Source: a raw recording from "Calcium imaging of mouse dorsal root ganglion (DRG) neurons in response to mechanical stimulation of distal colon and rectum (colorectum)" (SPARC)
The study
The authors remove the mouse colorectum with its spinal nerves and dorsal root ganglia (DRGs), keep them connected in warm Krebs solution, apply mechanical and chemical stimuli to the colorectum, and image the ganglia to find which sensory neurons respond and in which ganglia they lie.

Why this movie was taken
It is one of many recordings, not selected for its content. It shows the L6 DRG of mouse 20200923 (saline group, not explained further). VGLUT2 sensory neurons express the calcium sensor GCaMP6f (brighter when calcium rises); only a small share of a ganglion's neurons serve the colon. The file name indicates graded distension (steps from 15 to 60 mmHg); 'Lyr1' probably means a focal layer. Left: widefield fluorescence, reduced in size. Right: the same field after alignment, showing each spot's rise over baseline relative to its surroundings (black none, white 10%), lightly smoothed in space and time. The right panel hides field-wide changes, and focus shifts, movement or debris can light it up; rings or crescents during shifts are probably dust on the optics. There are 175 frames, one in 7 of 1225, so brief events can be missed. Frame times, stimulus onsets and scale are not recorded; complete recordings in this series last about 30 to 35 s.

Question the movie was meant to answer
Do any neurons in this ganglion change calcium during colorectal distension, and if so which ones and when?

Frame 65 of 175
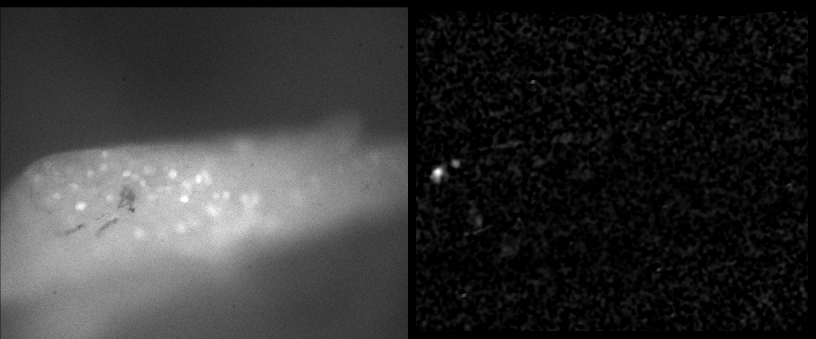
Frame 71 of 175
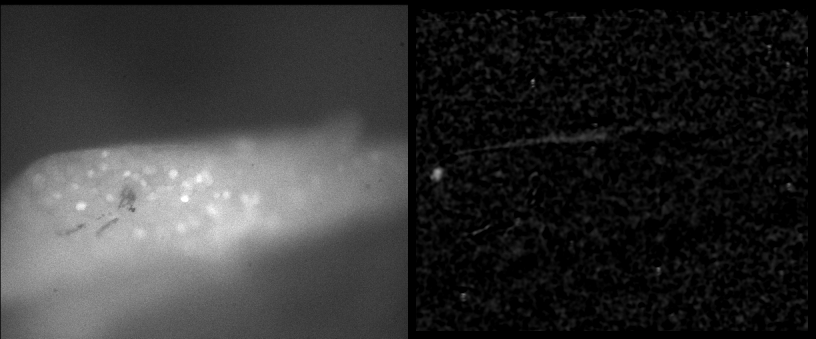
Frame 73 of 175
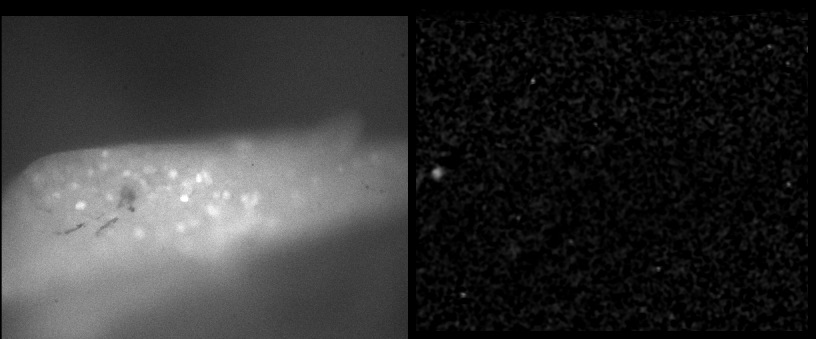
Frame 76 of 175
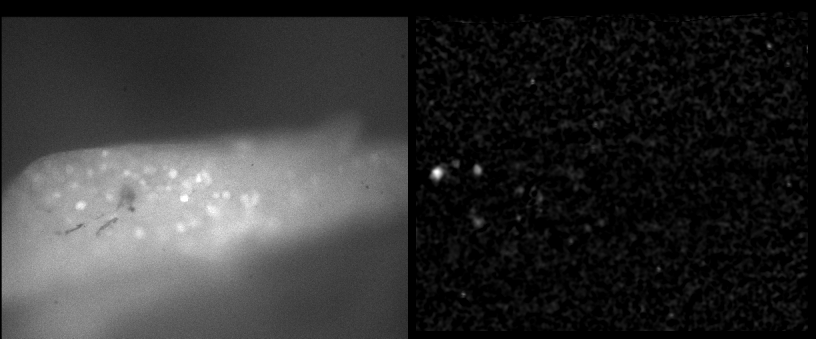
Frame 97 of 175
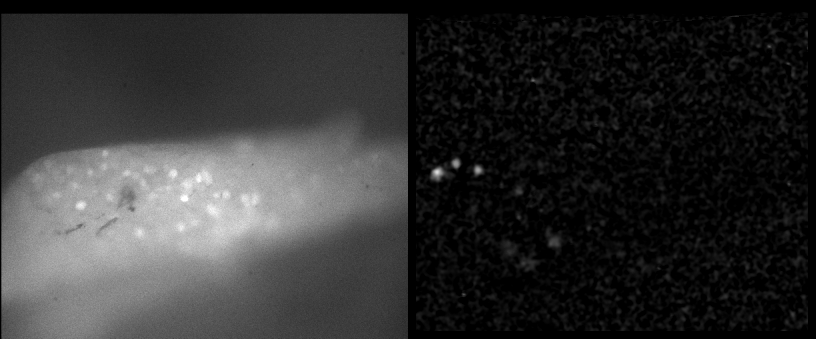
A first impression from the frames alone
Two neighbouring afferents tend to burst in alternation under a held load. In the frames, the close neighbour is bright and the third soma weak or absent at 50. At 60 the third soma is up and the neighbour nearly gone; at 65 this reverses. In episode 3 the third soma is strong while the neighbour is faint (80-90). In episode 4 the neighbour is up at 116-120 and the third soma at 125. They are co-active at onsets, at 55 and at 97-100, so the alternation is partial. It recurs in more than one episode while the ganglion is held displaced. Inference: tension may shift slowly between two wall regions, as in residual contraction or a travelling ripple, or two endings may oscillate near threshold. Interaction between somas or through glia inside the ganglion is more speculative.

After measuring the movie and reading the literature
No steady turn-taking between two gut neurons
Two neighbouring nerve cells that respond to stretch of the mouse gut each brighten repeatedly while the pressure is held, but measuring every available frame shows no consistent turn-taking, and a second recording hints that they may even rise together.

The tests that would settle mechanism cannot be run here: the full-rate recording, intraluminal pressure, wall video and a muscle relaxant are unavailable. What can be tested is whether two neighbouring L6 neurons take turns while the gut is held stretched. They do not do so consistently: only 1 of 3 testable held steps shows a negative correlation, and 0 of 3 in the second recording of what is probably the same pair. This is one pair in one animal.

The fluctuations themselves are real. Measured in the raw panel, with residual motion of at most 0.2 px, each cell's band-passed variation during the steps is several times its quiet level. The first reader's frames are also broadly right: at frame 50 B is at 13.5% and C at 2.4%, and at frame 90 they are at 4.5% and 9.4%.

The pattern disappears when all frames are used. Correlations per step are -0.27, +0.37 and +0.16, and their mean is ordinary for unrelated series (P about 0.65). Leaving out the onsets gives -0.06, +0.28 and -0.03. The cells move in opposite directions in 33 of 68 frame steps, and 4 of 9 B peaks coincide with a C peak (chance 2.7).

Excerpting could have produced the impression. In the frames the reader saw, the cells moved oppositely in 10 of 17 steps; taking every fifth frame gives from 3 of 12 to 7 of 9, depending on where one starts. This movie already keeps only one raw frame in seven, so faster relations are untested. Display processing added contrast: the panel shows B as black at frame 90, partly because bright cell A sits beside it.

Several results limit the conclusion. Step 2 is negative on its own. A true correlation of -0.3 would be detected only 39% of the time, against 81% for -0.5. In Lyr2 the pair leans positive (P 0.05-0.08), so I do not claim independence; weak shared drive or light spread could explain it. One pair of spots in another ganglion (L5) is negatively correlated (r -0.40, P=0.01), though one of them is not clearly a step responder; 0 of 21 pairs in Lyr3 and 0 of 10 in S1 are.

Why the cells fluctuate is untested. Repeated transients under held stretch are already known in mouse rectal afferent endings, even with muscle paralysed (PMC3791392), so irregular firing alone could suffice. Contraction is not excluded, since the 2021 recipe lists no nifedipine. With no consistent anti-correlation, there is no need for inhibition between somata or through glia. Nothing new remains beyond a negative pair test.

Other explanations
1. Weak or partial alternation (true r about -0.2 to -0.3): about 7%. For: step 2, low power. Against: 2 of 3 Lyr1 steps and 3 of 3 Lyr2 steps are positive; onset-excluded step 2 is -0.06.

2. Weak shared drive making the two cells rise together (common wall tension, or light spread between cells): about 12% as the main account. For: Lyr2, r +0.32 to +0.50, P 0.05-0.08. Against: Lyr1 mean is near zero. Not separable here. The 2021 paper's Krebs recipe lists no nifedipine, so contraction is not excluded.

3. Display processing: exaggerates the contrast but does not create an anti-correlation. The panel value for B falls with A (-1.49 per %), and only slightly with C (-0.27 per %). Panel correlations are themselves mixed (-0.24, +0.48, +0.09).

4. Inhibition between somata or through glia: about 1%. Untested, and there is no anti-correlation to explain.

5. Motion or focus as source of the fluctuations: under 3%. Residual motion is at most 0.2 px and the cells' time courses differ.

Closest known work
Nearest, opened (passages): PMC3791392. Maintained stretch of mouse colon evokes repeated calcium transients in rectal afferent endings, simultaneous along one axon, at reported mean and shortest intervals of 2.8 and 1.4 s, in nifedipine and hexamethonium. Same: repeated transients under held stretch, without need for contraction. Differs: endings instead of somata, and no comparison between afferents in the passages read. What is left as new here: nothing beyond a negative pair test in one ganglion.

PMC6513768 (opened, passages): same lab and similar preparation, L6 distension responses and afferent classes; no pair timing in the passages read. Its recipe contains nifedipine.

PMC7991386 (opened, passages): source method paper.

PMC9330736 (search abstract only): glial purinergic activation affects DRG neuron activity in vivo; excitation, not alternation.

PMC5017920 (coupled activation of sensory neurons): seen only in a reference list, not opened.

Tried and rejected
- My first draft called the cells independent. Withdrawn: Lyr2 leans positive (P 0.05-0.08), so only 'no consistent alternation' is kept.
- My first draft said B and C have distinct steady spacings. Withdrawn: all gaps are B 10, 10, 14, 5, 18, 8, 11, 9 and C 6, 7, 22, 6, 7, 5, 8, 18 frames, which are irregular and overlapping.
- Raw, detrended and band-passed correlations, two baseline references; all pairs and lag scans (no consistent antiphase lag in Lyr1); rise-only correlations 0.03, -0.02, 0.10; high-pass scale sweep; onset-excluded and peak-coincidence tests.
- A first power run in a check gave 1.0 throughout and is superseded by the more conservative a check.
- Could not be run: full-rate (1225-frame) correlation, pressure or wall video, relaxant.

